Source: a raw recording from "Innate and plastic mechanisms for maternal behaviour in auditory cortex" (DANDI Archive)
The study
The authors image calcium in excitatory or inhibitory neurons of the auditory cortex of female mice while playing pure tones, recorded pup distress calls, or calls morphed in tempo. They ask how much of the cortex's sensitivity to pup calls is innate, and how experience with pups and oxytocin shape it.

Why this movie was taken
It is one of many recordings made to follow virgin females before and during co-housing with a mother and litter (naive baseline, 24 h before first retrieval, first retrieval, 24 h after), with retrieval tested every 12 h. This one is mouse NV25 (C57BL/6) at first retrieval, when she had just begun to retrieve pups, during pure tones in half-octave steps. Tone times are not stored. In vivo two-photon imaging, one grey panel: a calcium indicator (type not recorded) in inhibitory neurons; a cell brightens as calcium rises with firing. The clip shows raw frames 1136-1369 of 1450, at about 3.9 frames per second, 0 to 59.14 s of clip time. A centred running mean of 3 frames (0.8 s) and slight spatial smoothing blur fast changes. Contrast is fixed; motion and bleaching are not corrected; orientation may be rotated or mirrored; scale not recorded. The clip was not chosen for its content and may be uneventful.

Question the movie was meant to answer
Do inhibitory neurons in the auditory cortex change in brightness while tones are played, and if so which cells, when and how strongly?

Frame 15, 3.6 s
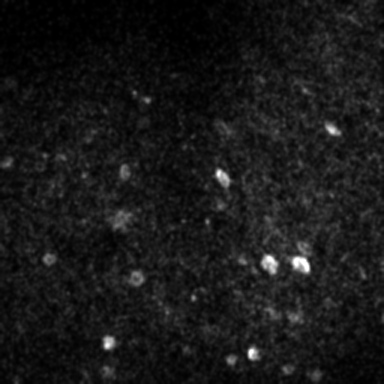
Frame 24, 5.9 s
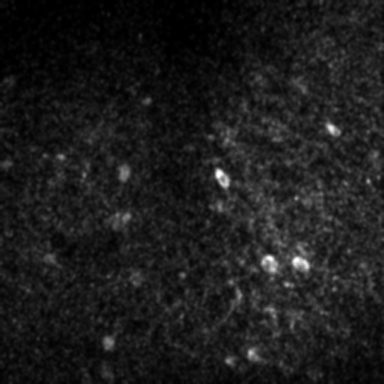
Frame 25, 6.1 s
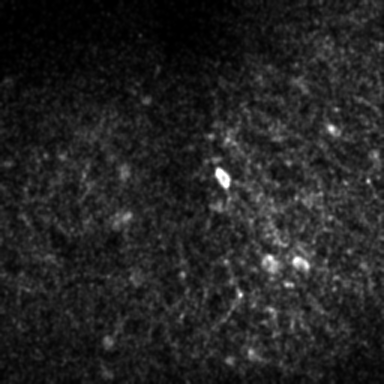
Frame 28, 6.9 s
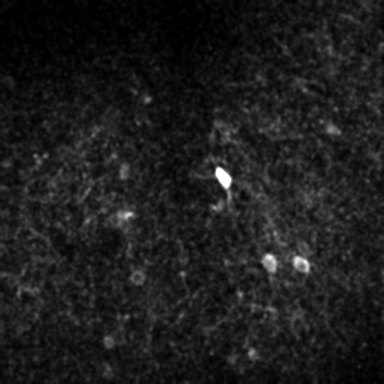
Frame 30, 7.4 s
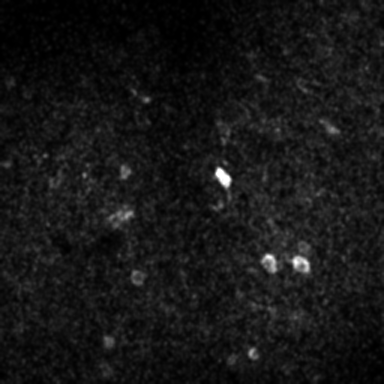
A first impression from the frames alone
One inhibitory soma and the surrounding neuropil share a 20-frame (5.1 s) schedule, with graded response size. Seen: mesh peaks near 1.3, 6.4, 21.8, 42.2, 47.4 and 52.5 s all fall on one 5.1 s cycle, and the middle soma rises in every one. Its whole body saturates at 6.4, 42.2 and 52.5 s, and it rises only about 1.7-fold at 21.8 and 47.4 s. It stays loaded for a second or so after the mesh fades, which suits calcium better than displacement. Inference: tones on a fixed schedule drive this cell, directly or through an evoked twitch or arousal. It is the strongest candidate answer to the recording's question, but tone times are missing.

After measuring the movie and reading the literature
Inhibitory cell follows a hidden repeating tone list
In one mouse, an inhibitory neuron and the fine fibres around it light up at fixed 5.1-second slots, in 6 of 12 slots, and the response size repeats every nine slots, as it would if nine tones were played in a fixed order; the tone times themselves are missing, so sound as the cause is inferred.

Tone times are missing and cannot be tested here, so what follows shows a clock and a repeating order, and infers sound as the cause.

The schedule is real. Five of five detected mesh peaks in this clip lie two frames past a multiple of 20 raw frames. The middle inhibitory neuron rises 1.3- to 2.4-fold in 6 of 6 slots where the mesh brightens, but the clip holds 12 slots, and in the other six it stays at 0.88-1.22. It does not rise on every cycle, and one smaller rise falls off the clock. The rises survive motion correction and neuropil subtraction, and outlast the mesh by one to three frames. Response size does not follow image shift. Few cells behave so: 4 of 36 bright objects rise in all six slots, two of them soma-like.

The clock belongs to the recordings, not this cell. The same raw-frame phase appears clearly in 2 of 3 other tone movies, weakly in NV41 (p=0.048), and not in the morphed-call movie (p=0.53); the NV41 call movie is unclear (p=0.11). The three-frame mean and excerpting blur onset by about a frame but cannot make a 20-frame period, since the same processing leaves the morphed-call movie without one. Display clipping flattens the three largest soma events. A light artefact fits poorly with six silent slots, although a dark region is not perfectly flat (r=0.53 with the mesh).

Response size is ordered in NV25. Of periods 4-12 only nine fits its 24 slots (F 17.8 against at most 2.2, p<1/3000), predicting left-out slots with R2 0.76. Two movies of different fields match at a lag of 54 slots, r=0.94, and at no neighbouring lag. Against this, 18, 27 and 54 fit equally well; nine rests on six within-movie pairs, three of them with a response. Nine half-octave tones, eight times, 20 frames each, after 10 frames, would give exactly 1450 frames: an inference. If so, graded size is mainly frequency tuning. I cannot name any frequency, and comparison across mice does not show a shared order. Tone-specific arousal remains possible in the mesh, whose source is also untested.

Biologically this is expected. The nearest paper I opened images interneuron tone responses in mouse auditory cortex (PMC10345144), and neuropil tuning is known to distort somatic tuning (PMC7269667). The source paper could not be opened. What is left as new is practical: these movies, archived without tone times, carry a recoverable trial clock and a likely tone order in one mouse.

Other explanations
1. Brain motion or twitch: shift size does not follow response size (rho=-0.03, 12 slots) and correction changes nothing. Two bright reference somata do not brighten, against a focus jump; slow z-motion is not otherwise testable. About 3%.
2. Arousal or startle to some tones: 6 of 12 slots near silent, same positions in two recordings, fast rise. Not excluded as a contributor: no behaviour record. About 10% as main cause of the mesh.
3. Light or scanner artefact every 20 frames: half the slots are silent and most somata do not follow. Against me: the dark region is not fully flat. It changes -9% to +20% and correlates 0.53 with the mesh over 12 slots, though only by up to 5 units on 29, so scattered or out-of-focus light is likely there. About 2%.
4. Neuropil contamination of the soma: ratios stable for r=0-1.5, slower decay. About 3%.
5. Size set by state or adaptation: period-nine repeats argue against; few pairs. About 15%.
6. Longer repeating order (18, 27, 54 slots): equal leave-one-out fit; only the 6 within-movie pairs favour nine. About 10%. It would leave tone-set size intact.

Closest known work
Nearest opened: PMC10345144 (passages), two-photon calcium imaging of PV, SOM and VIP interneurons in mouse A1 during pure tones in pseudo-random order, with motion and 0.8 neuropil correction. Same: tone-evoked interneuron soma calcium. Differs: noise damage, known tones, typed cells. Left as new: only the recovery of a trial clock and a likely nine-slot order from an archive without tone times, a practical result and not new biology.
PMC7269667 (opened, passages): neuropil signal can change a neuron's apparent best frequency. Differs: neuropil is removed, not studied.
PMC4460767 (opened, passages): tone tuning of VIP and PV neurons by patch; spikes only.
PMC5614559 (opened, passages): locally mixed tuning of thalamic boutons; different axons.
PMC8387235 (opened, passages): same co-housing paradigm, tones only to locate auditory cortex.
PMC7331716, PMC6997498: not opened, search abstracts only.

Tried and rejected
Dimming of neighbouring somata in responsive slots: mixed, partly over-subtraction. Re-finding the soma in the second NV25 movie: other field, image correlation 0.13. Period folding in NV33 or NV41 alone: too few slots; F or R2 does not single out nine. Cross-mouse order: r 0.76 (NV33-NV41), 0.46 and 0.54 (NV25 with the others), but the NV41 pup-call movie also gives 0.66 with NV33, so this is no evidence for a shared tone order. The dark region as a clean control: rejected in both NV25 movies. Period nine above 18, 27 or 54 by leave-one-out: not separable.

